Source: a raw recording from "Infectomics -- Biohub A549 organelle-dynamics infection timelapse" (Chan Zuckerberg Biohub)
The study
Live A549 human lung adenocarcinoma cells carrying a fluorescent organelle reporter and a viral-infection sensor are imaged in 3D over time on Mantis, a combined label-free and light-sheet microscope. The archive covers uninfected, Zika and Dengue conditions; with this marker, nine fields each were filmed of uninfected control (well A2) and Zika virus (well B2).

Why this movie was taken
It is one field of that systematic collection, not chosen for what it shows. Zika virus was added at MOI 5 before filming. Top panel: fluorescence, green = TOMM20 (mitochondria), magenta = mCherry infection sensor. From general knowledge, not the record, such sensors are anchored in the endoplasmic reticulum and move into the nucleus once cut by the viral protease. Bottom panel: label-free phase of the same field, one plane. 55 frames, 30 min apart, from 3 h to 30 h after infection (taking the archive's 'hours post perturbation' as the first frame); 0.186 µm per pixel. Fluorescence is a projection that may not span the whole cell depth, shown at gamma 0.7 with fixed contrast; the brightest parts can saturate. Bleaching, drift and focus are uncorrected. Fields of one well may overlap.

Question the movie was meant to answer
Do sensor signal, mitochondria and cell shape change over the hours after Zika virus is added, and if so, when and in which cells?

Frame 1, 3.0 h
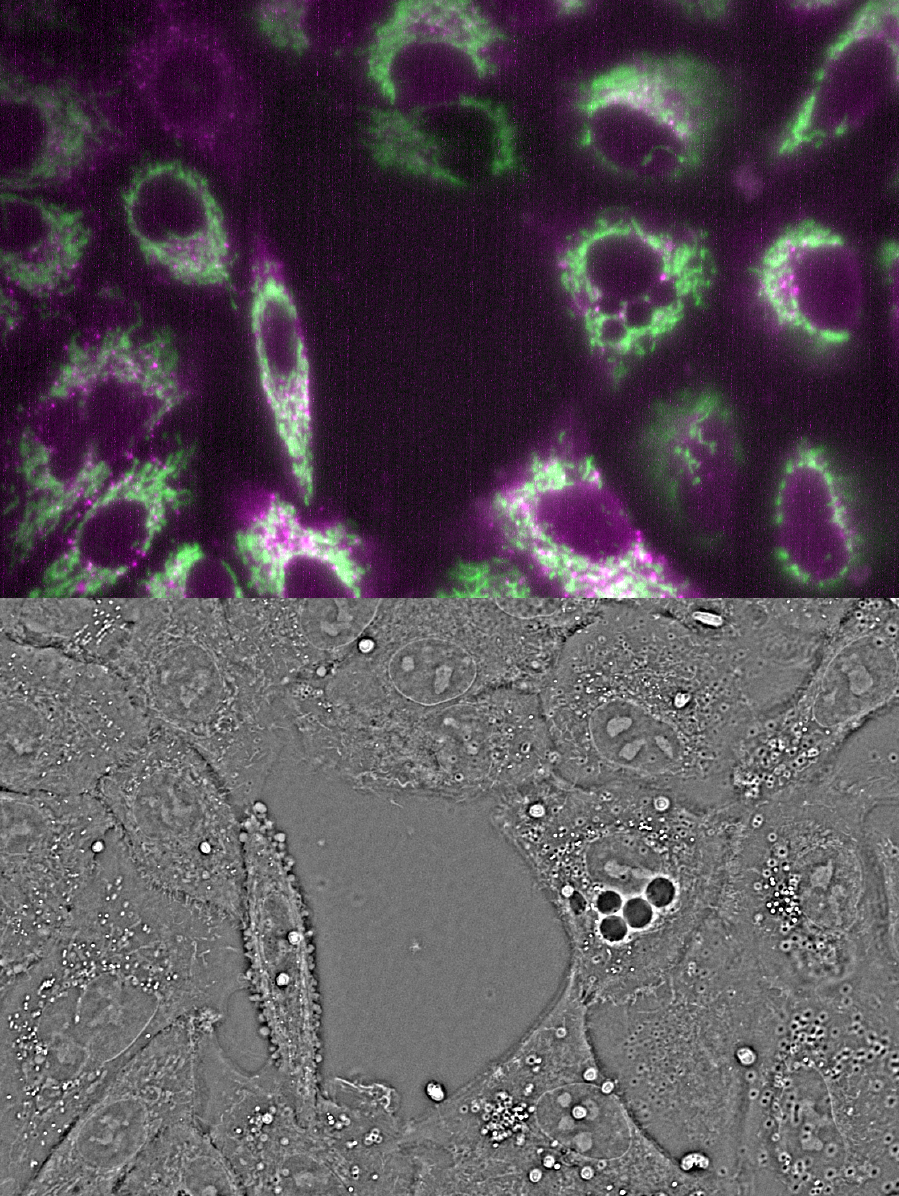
These A549 lung epithelial cells have had Zika virus for about 3 h. In other work, the virus enters by endocytosis, and its RNA is translated at the endoplasmic reticulum into one polyprotein. The host and the viral NS2B-NS3 protease cut this polyprotein, and replication compartments form in remodelled ER membrane. If the sensor works as such reporters usually do, the protease frees mCherry from the ER to enter the nucleus, so a rising nuclear-to-cytoplasmic ratio would mark infection cell by cell.

The cells look mostly healthy. They are spread and flat around a bare gap, with smooth nuclear outlines and prominent nucleoli. TOMM20 shows mitochondria as dense threads and short rods gathered around the nuclei. The sensor lies mainly in perinuclear cytoplasm, with bright puncta that may be lysosomes or reporter aggregates. Several nuclei already carry a weak haze, which could be uncut ER sensor above or below the nucleus, or basal leakage; one frame cannot show cleavage. Sensor levels differ between cells, so each must be its own baseline.

Two cells stand out. One bordering the gap holds several large vacuoles beside its nucleus that exclude mitochondria, and a narrow spindle cell bears many small surface blebs. Both may predate any viral effect.

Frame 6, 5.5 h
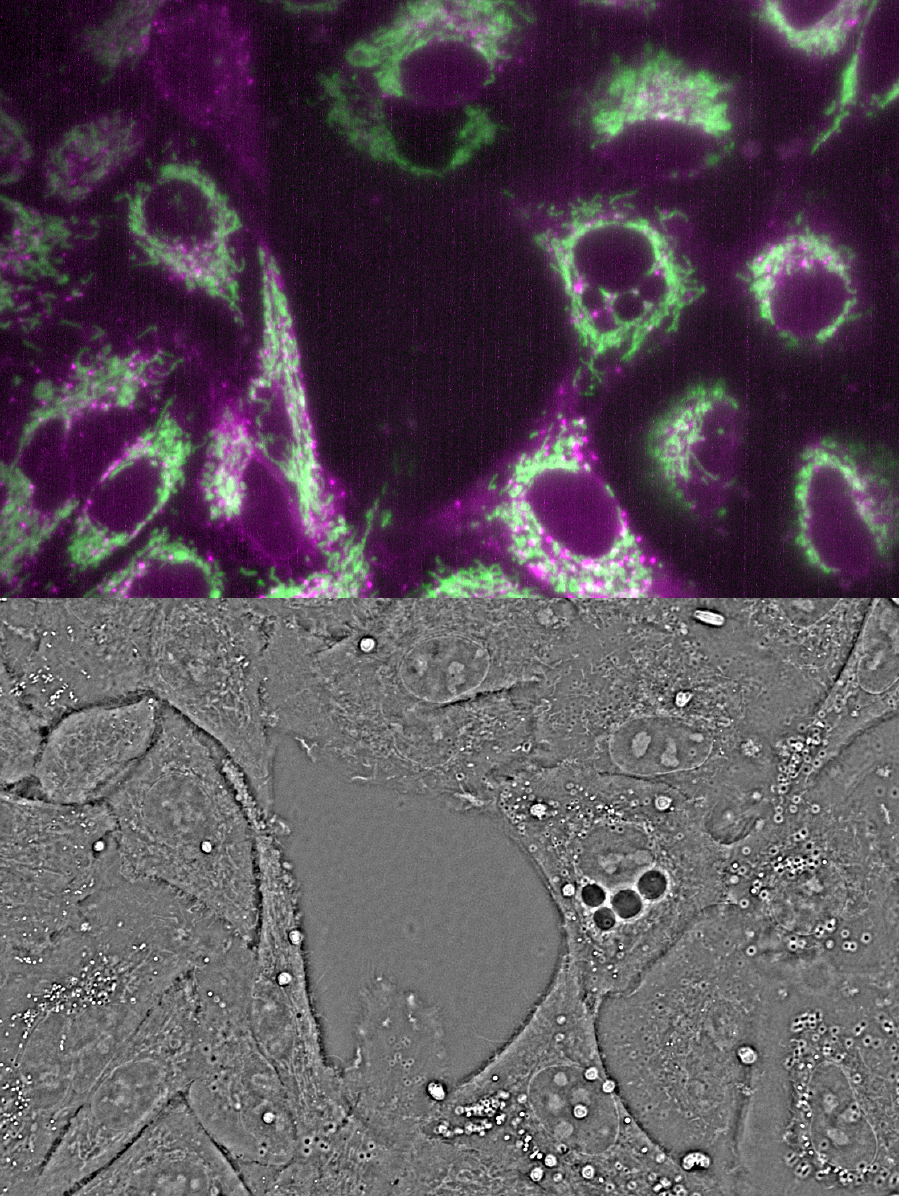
The cells are still behaving as motile, adherent epithelium, with no convincing sign yet of viral protease activity. The blebbed spindle cell has lost its blebs and stretched along the gap edge, its mitochondria lining up with its long axis. Blebs form where membrane detaches from the actin cortex, so their loss suggests restored cortical attachment and respreading; they were not an early step toward death. The neighbour below moved up alongside it, and a thin lamella at the base of the gap repeatedly ruffled and withdrew before spreading again.

At the far left, one cell has drawn in to a compact lens with sharp borders, perhaps through contraction or detachment. The vacuolated cell keeps its large vacuoles and a threadlike mitochondrial network.

Sensor puncta look more distinct in several cells, partly perhaps from focus. Nuclear haze shows no sustained rise over perinuclear signal, so cleaved sensor is either absent or below detection.

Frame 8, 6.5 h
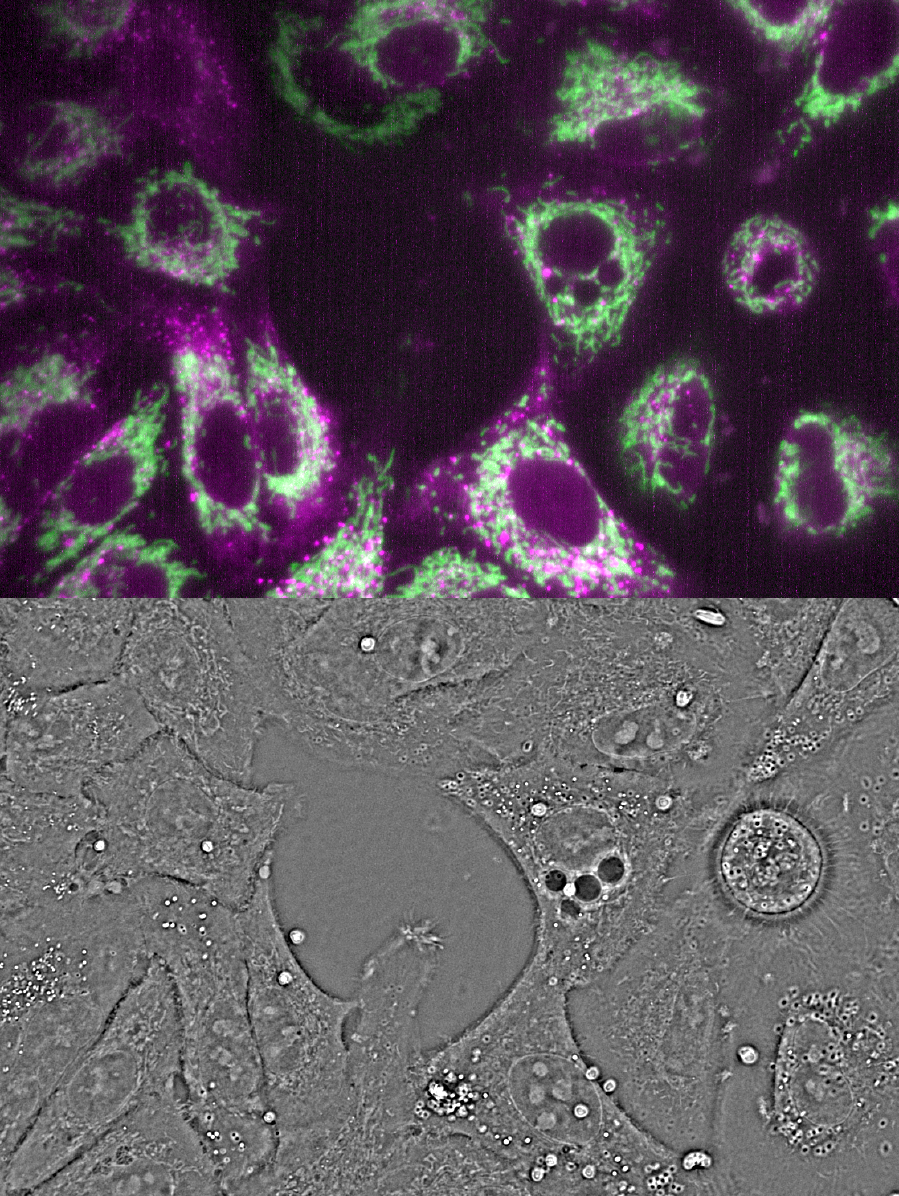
One cell right of the vacuolated cell has rounded up, probably to enter mitosis. It was still spread at 6.0 h and half an hour later is a refractile sphere ringed by fine radial fibres, probably retraction fibres, which in other work keep a mitotic cell tethered while cortical tension rounds it. Its mitochondria have packed around a small TOMM20-poor centre, which could hold the chromosomes. No chromosome plate is resolved, so rounding before death remains possible; division or blebbing should decide.

Elsewhere, the cells keep remodelling reversibly. The spindle cell has shortened and broadened beside its neighbour, its mitochondria now curving around the nucleus. The compact far-left cell has flattened again, so its contraction was temporary and not lasting detachment. The lamella at the gap's base withdrew, then extended again with a ruffled tip.

Sensor puncta have become more prominent in cells bordering the gap, but no nucleus clearly gains mCherry over its surrounding cytoplasm, so viral protease activity is still not evident.

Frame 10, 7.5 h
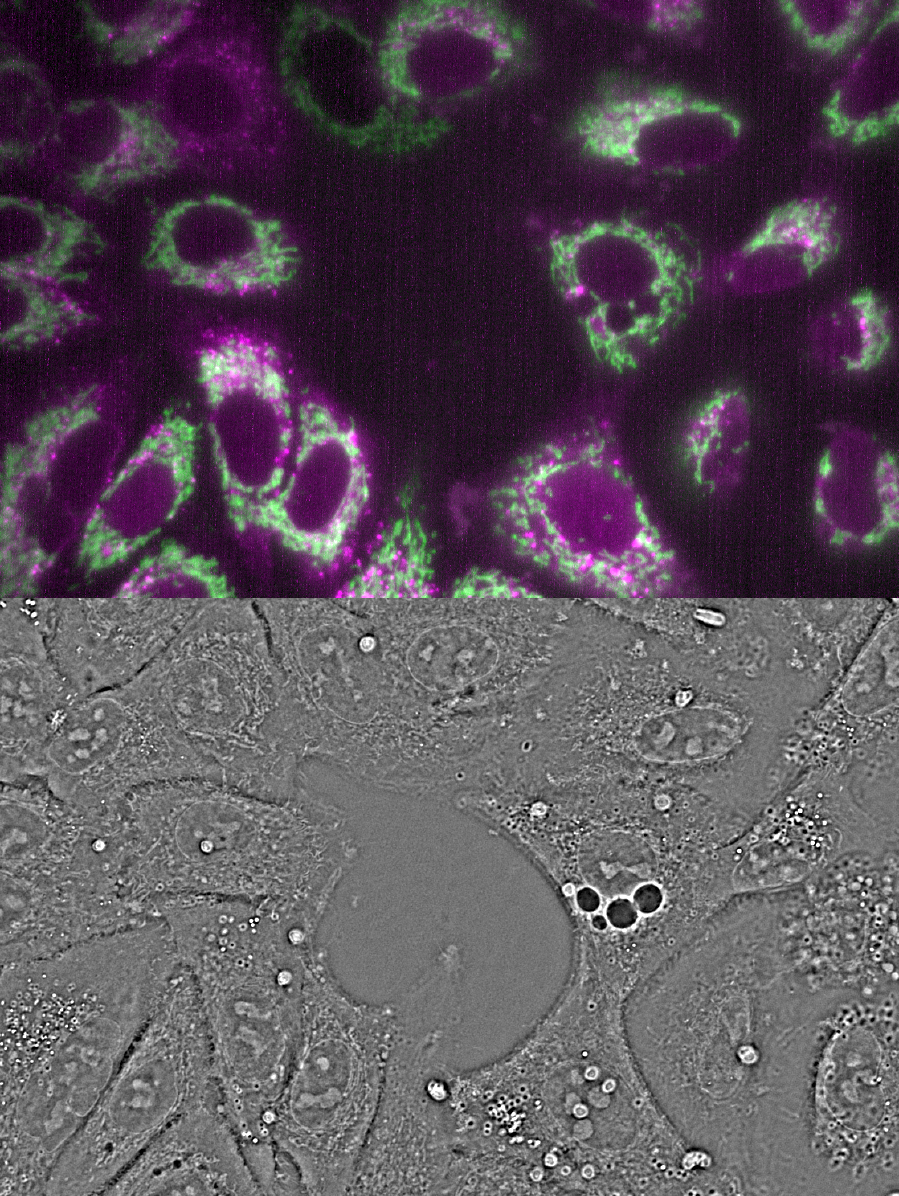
The rounded cell has divided, which settles the earlier doubt: it rounded for mitosis, not death. By 7.0 h two daughters lay where the sphere had been, so anaphase and cytokinesis fell between frames. By 7.5 h the upper daughter has flattened and moved away, with nucleoli visible again, while the lower one is still granular and partly spread. In each, mitochondria sit mostly to one side of the nucleus, a common arrangement while a daughter respreads. If this cell is infected, infection had not stopped it dividing by this time.

Diffuse mCherry is slightly stronger in the nucleus of the large cell below the vacuolated one, by roughly a tenth over this hour, while several other nuclei held steady or dimmed. A shared brightening from focus therefore does not explain it, and early sensor cleavage is possible, though a change this small in one cell proves little. In the daughters, mitotic mixing of nuclear and cytoplasmic protein could add to nuclear signal. A continued rise over each cell's cytoplasm would support protease activity.

The lamella in the gap has thinned and mostly withdrawn, and the vacuoles persist.

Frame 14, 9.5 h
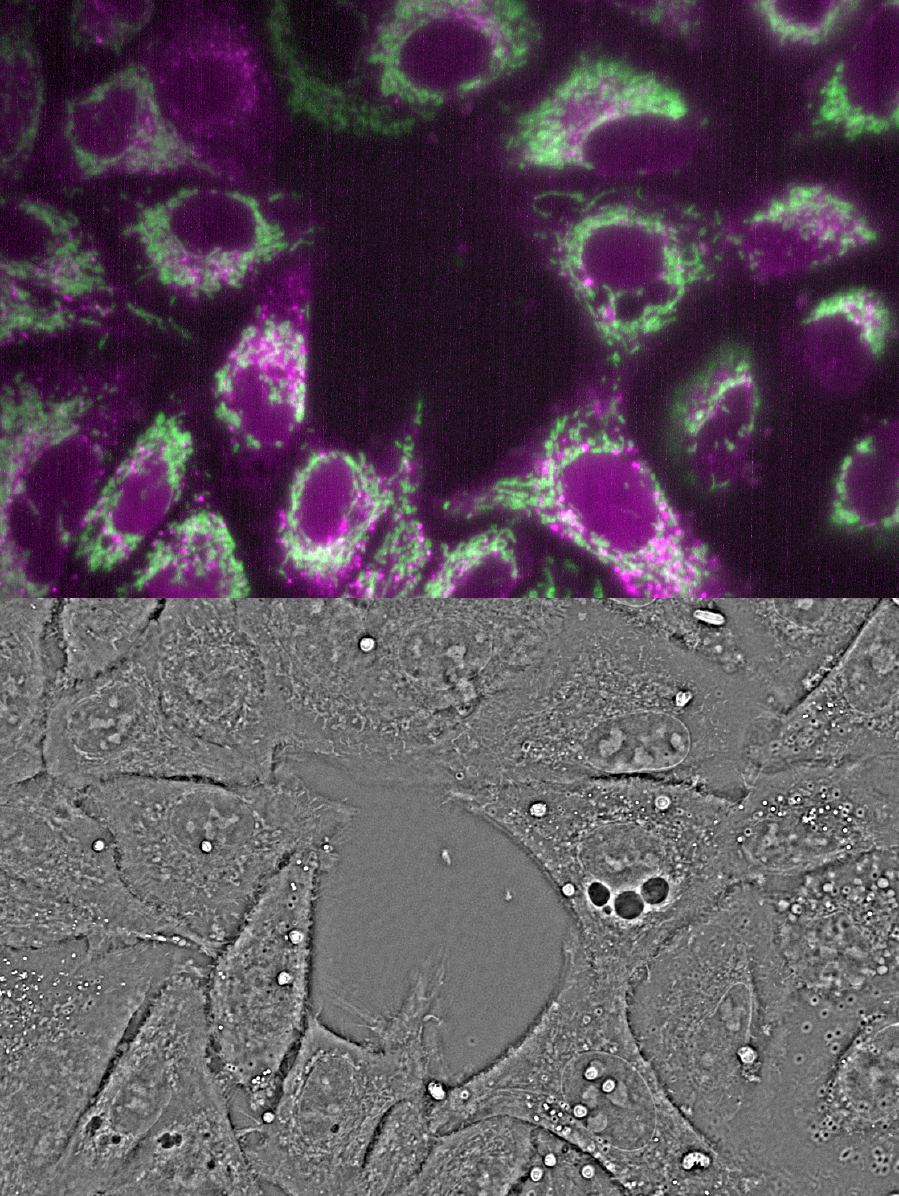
The cells at the gap are still rearranging as motile epithelium. The two neighbours on its lower-left border have parted: the lower one, the spindle cell that was blebbed at 3 h, slid down toward the gap's base, losing most of its overlap with the other between 9.0 and 9.5 h. The upper cell narrowed into a spindle of its own with a taut, straight free edge, which suggests tension along its cortex, and its mitochondria now partly overlie the nucleus.

The large cell below the vacuolated one has pushed an arm along the gap's base and filled it with mitochondria, probably carried there along microtubules. The lamella beside it regrew after withdrawing, with a thin mitochondrial file entering it by 9.5 h.

The large cell's nucleus has gained diffuse mCherry at almost every step since about 6.5 h, while its cytoplasm has not. Its nuclear-to-cytoplasmic ratio, steady near 0.45 until 6 h, is now almost 0.9. This is the first sustained sign consistent with sensor cleavage in the field. The cell left of the gap still stays near 0.5, so the change is specific to some cells. The lower daughter is still granular, with mitochondria capping one side of its nucleus. Elsewhere mitochondria remain threadlike, with no field-wide collapse or fragmentation.

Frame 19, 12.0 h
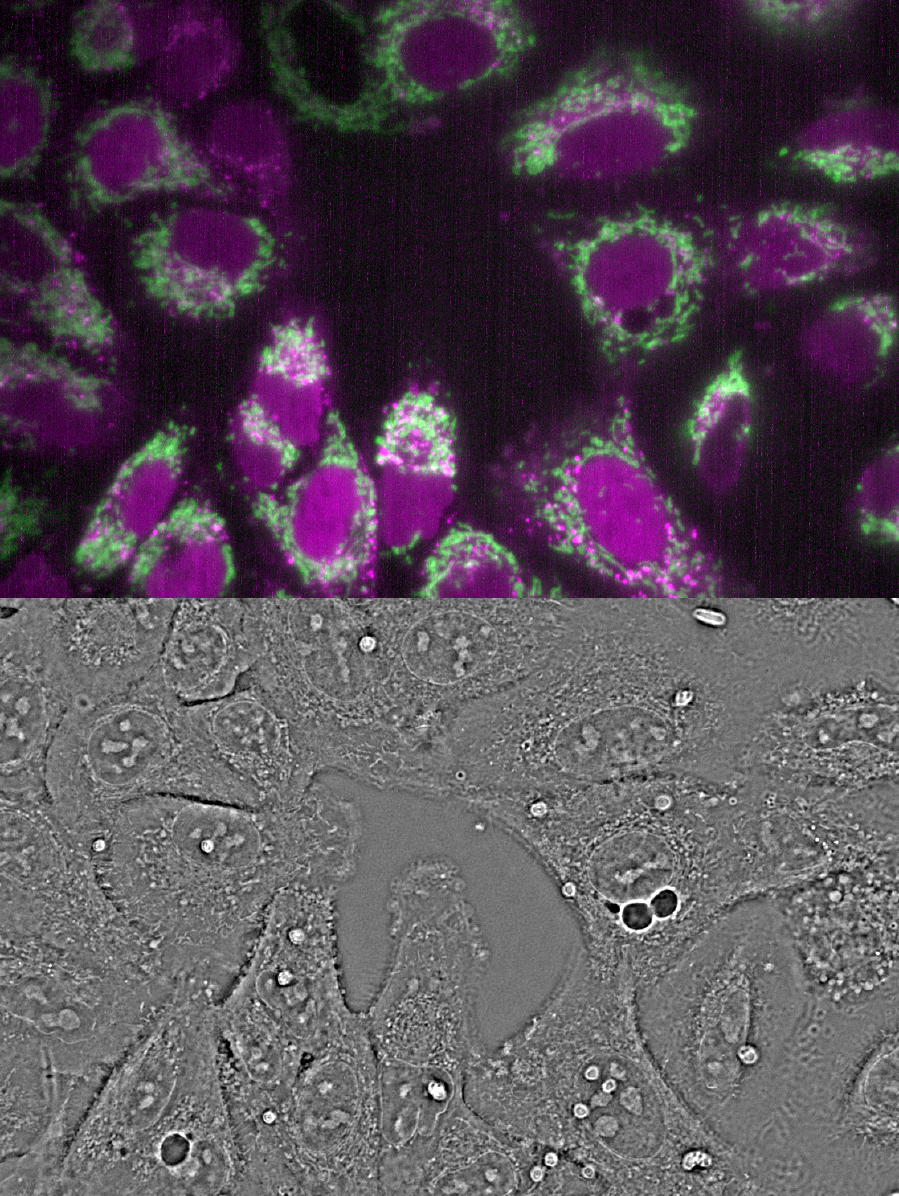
Cell division continues here some 12 h after virus was added. The upper cell on the gap's left edge, which had become a spindle by 9.5 h, rounded by 10.0 h, was two daughters by 10.5 h, and both have respread. It was the neighbour of the spindle cell blebbed at 3 h; that cell lies just below, undivided. A cell near the upper-left edge also rounded and divided between 10.0 and 11.0 h, and one at the upper-right edge rounded on retraction fibres at 10.5 h and respread smaller by 11.0 h, probably after dividing partly out of view. Into the gap's base, a migrating cell pushes a broad ruffled lamella, its mitochondria packed ahead of its nucleus.

Diffuse mCherry has now risen over cytoplasm in several nuclei, most clearly in the large cell below the vacuolated one, whose ratio passed 1 at about 10 h and is near 1.6. That cell did not divide, so mitotic mixing cannot explain it. The pattern fits early protease cleavage; in other A549 work, a similar Zika sensor entered nuclei between about 8 and 12.5 h [PMC5850402]. A nucleus at the top edge stays dark, probably because that cell expresses little sensor.

Vacuoles in the lower-left cell enlarged, then resolved to one prominent vacuole; fusion is possible. The vacuolated cell now shows two large vacuoles, not three. Mitochondria mostly remain threadlike.

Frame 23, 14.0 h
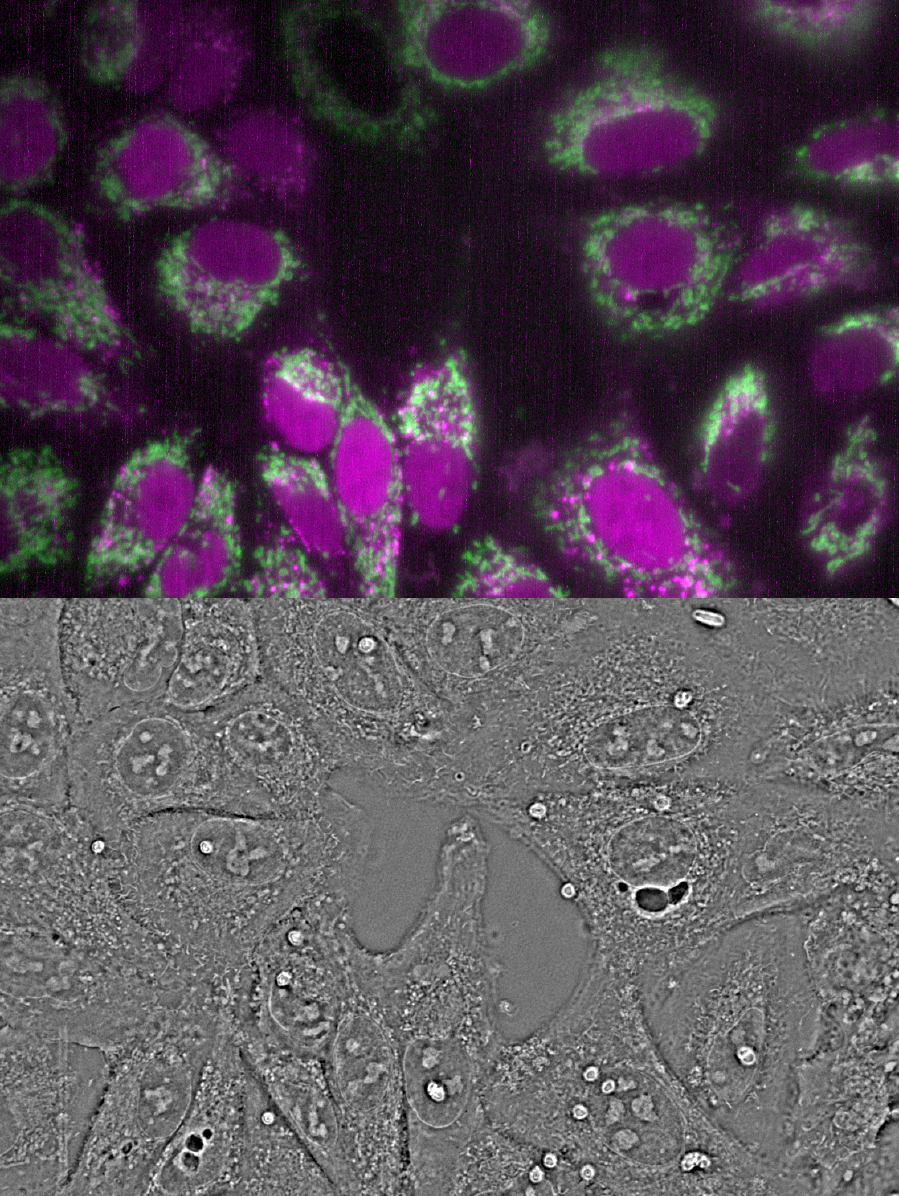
Sensor mCherry continues to build up in the nuclei of more cells, which strengthens the case for early viral protease cleavage. The large cell below the vacuolated one and the elongated cell at the gap's lower left now have nuclei about twice as bright as their diffuse cytoplasm. The migrating cell and the upper spindle-cell daughter follow, and the cell left of the gap has risen more slowly, from about half its cytoplasm at 9.5 h to just above it now. The nucleus of the sensor-poor cell above the gap stays dark in the same frames, so a field-wide focal shift is unlikely to explain the rise. The cells thus seem to cross the threshold at different times, as expected if infection or sensor level differs between them. Rising expression or leakage of the sensor is still possible, and puncta persist.

These cells still move and hold their shape. The migrating cell drew its broad lamella into a narrow process with a ruffled tip, which by 14.0 h nearly spans the gap. Its mitochondria follow into the base, and TOMM20 shows no general mitochondrial collapse.

The vacuoles are also being remodelled. The lower-left cell's single large vacuole gave way to several small ones by 13.0 h, perhaps by fission or by shrinkage, and the vacuolated cell's pair flattened into an irregular joined shape by 14.0 h.

